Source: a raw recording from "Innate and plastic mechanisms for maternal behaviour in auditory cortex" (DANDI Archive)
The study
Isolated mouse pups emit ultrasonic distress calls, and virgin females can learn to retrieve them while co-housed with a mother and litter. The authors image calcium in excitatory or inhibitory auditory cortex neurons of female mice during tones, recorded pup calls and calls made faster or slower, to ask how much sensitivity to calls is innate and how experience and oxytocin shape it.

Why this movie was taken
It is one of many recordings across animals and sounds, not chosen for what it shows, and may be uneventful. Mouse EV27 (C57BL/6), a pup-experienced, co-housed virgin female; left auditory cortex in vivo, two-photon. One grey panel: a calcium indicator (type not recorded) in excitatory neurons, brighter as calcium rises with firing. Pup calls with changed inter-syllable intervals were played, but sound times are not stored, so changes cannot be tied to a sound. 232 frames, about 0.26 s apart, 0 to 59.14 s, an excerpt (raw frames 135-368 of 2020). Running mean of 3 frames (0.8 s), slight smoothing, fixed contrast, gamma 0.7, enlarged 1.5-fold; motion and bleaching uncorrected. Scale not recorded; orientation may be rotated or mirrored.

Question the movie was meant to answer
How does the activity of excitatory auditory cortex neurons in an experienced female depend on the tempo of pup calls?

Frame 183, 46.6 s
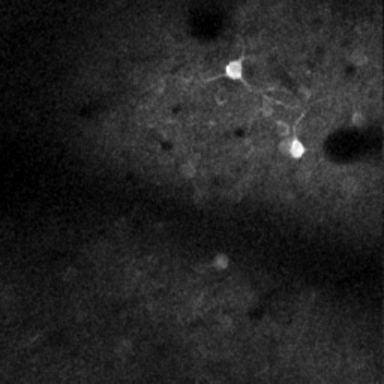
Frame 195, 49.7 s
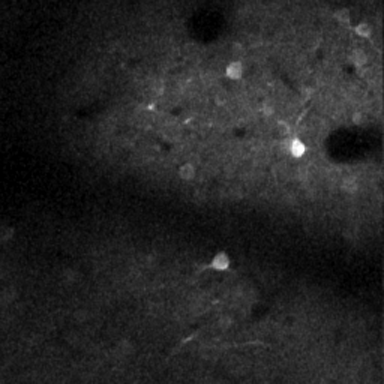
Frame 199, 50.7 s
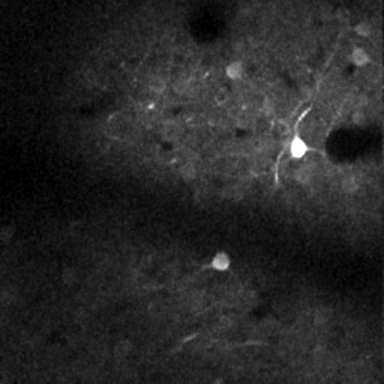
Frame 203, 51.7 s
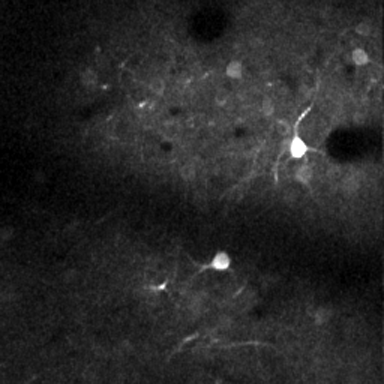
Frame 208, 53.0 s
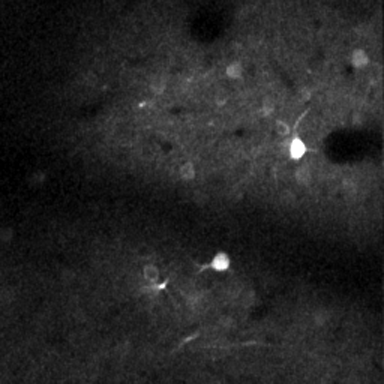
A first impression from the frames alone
A broad, staggered surge recruits a large share of the visible excitatory network once in a minute. Seen: from about 48.5 to 53 s roughly 18 sites begin rising within about two seconds (count from my notes), and the neuropil brightens by about a tenth. At other times events involve one to a few cells. Known: auditory cortex firing is usually sparse, so a broad event fits recurrent amplification, arousal or a strong common input. Inference: it resembles a network event more than a typical single-sound response. My summary also records a similar surge in this field during tones, which argues against call specificity.

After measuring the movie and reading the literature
A burst of brain-cell activity, partly double-counted
In one mouse's auditory cortex a real burst lit up about a third of the active spots within five seconds, but many spots are branches of the same neurons, and among 24 visible cell bodies only 6 to 9 started together, which is beyond chance only under a lenient detection threshold.

What speaks against the finding comes first. The claim needs many separate cells starting together, and by strict criteria they do not: 6 of 24 hand-picked somata start within 2 s (p=0.11), or 5 of 23 if one doubtful body is dropped (p=0.41). Merging correlated sites that may be branches of one cell leaves 9 onsets, not even the movie's maximum of 10 (p=0.46), and coarse tiles give p=0.13. Tests that would give a cause, alignment to sound, pupil or running, cannot be run.

Something real nevertheless happens. After registration and local background removal, 23 of 152 onsets fall in one 2-s window at frame 197; no shuffle exceeded 17. Between frames 190 and 208, 31 of 97 sites start. A lenient soma threshold gives 9 of 24 within 2 s (p=0.006), and unmerged sites away from the brightest cell are also in excess (p=0.007; merged 0.057). The verdict therefore depends on threshold and on how branches are assigned. One neuron beside the right-hand vessel lights its dendrites and clips the display; 12 of 26 onsets in frames 189-199 lie near it. Two cells begin already at 45 s, and lower-field cells mostly at about 50-52 s.

Could processing have produced it? The image is still then, focus is nearly unchanged (0.841 versus 0.854), and dividing out overall brightness leaves 20 onsets, still above every shuffle. The 3-frame mean blurs timing but is present in the shuffles too. A single focal plane cuts dendrites into separate spots, which does inflate breadth. The one-minute excerpt means 'once in a minute' says nothing about rate, and dimming after a 4-px shift at 38-44 s exaggerates contrast. Neuropil is 7-14% up, but so is the dark vessel shadow.

Bursts of raw sites clearly exceed shuffles in 2 of 5 other movies, EV27 tones and NV50, so they are not special to tempo-changed calls. The tone burst does not recruit these 24 somata jointly (p=0.84), nor a shared pattern beyond the bright cell.

I read this as an ordinary bout of variable ensemble size, its breadth overstated; cause is untested. The source paper could not be opened; the record is silent on bursts. The nearest opened paper, PMC6737089, already describes quiet and active periods with pyramidal ensembles of widely varying size in awake mouse auditory cortex. Nothing of a new kind is left.

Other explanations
(1) A distinct network-wide event beyond ordinary ensemble variability. For: lenient somata 9 of 24 in 2 s, p=0.006; raw sites; gain-normalised raw sites. Against: strict somata p=0.11, merged p=0.46, tiles p=0.13. Likelihood 0.25.
(2) Pure artefact (motion, focus, brightness gain). For: it follows a displacement with dimming. Against: still image, focus match 0.841 versus 0.854, raw count survives gain division. Below 0.05; the remaining 0.05 is other.
The following are possible triggers, not alternatives, and all untested: (3) arousal or rebound after the movement; order fits, and cells r2, n4, n14 give no large transients after about 40 s, but onset rate does not follow displacement (r=-0.19); (4) a sound response, cannot be tested without sound times; (5) recurrent amplification, needs spike-scale timing.
(6) Part of the neuropil rise is out-of-focus light from active processes: the vessel shadow brightens too.

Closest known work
Nearest: PMC6737089 (opened, passages read): two-photon imaging of pyramidal neurons in awake mouse A1; ongoing activity alternates between quiescence and higher activity, and ensembles vary widely in size in silence and during tones. Same: occasional large co-active groups of excitatory cells. Differs: 30 Hz with spike inference, known sounds, layers known, no pup experience. Left as new: only that one such bout occurs in a pup-experienced female during a call session, which is not a new kind of event.
PMC2214813 (opened): awake rat, under 5% of neurons strongly driven at any instant; 50-ms windows, so not directly comparable.
PMC8186908 (opened): all-or-none auditory cortical population responses, at a different scale and preparation.
PMC8387235 (opened): co-housed virgins, photometry and units; no cellular bursts in the passages read.
PMC13326863 (abstract only): movement and arousal shape auditory cortex activity.

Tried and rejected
Merging by whole-trace correlation at any distance erased the burst (7 onsets or fewer, p=0.99) but merges co-active cells by construction; replaced by distance-limited merging, tiles and somata. Automatic blobs: 181, mostly noise. Hand-picked somata may be biased. Onsets versus image speed: -0.41. Shared ensemble across EV27 sessions: failed without the bright cell and in somata. First plotting script crashed. Cannot be run: alignment to sound, pupil or running (no logs), recurrence in all 2,020 raw frames (excerpt only).

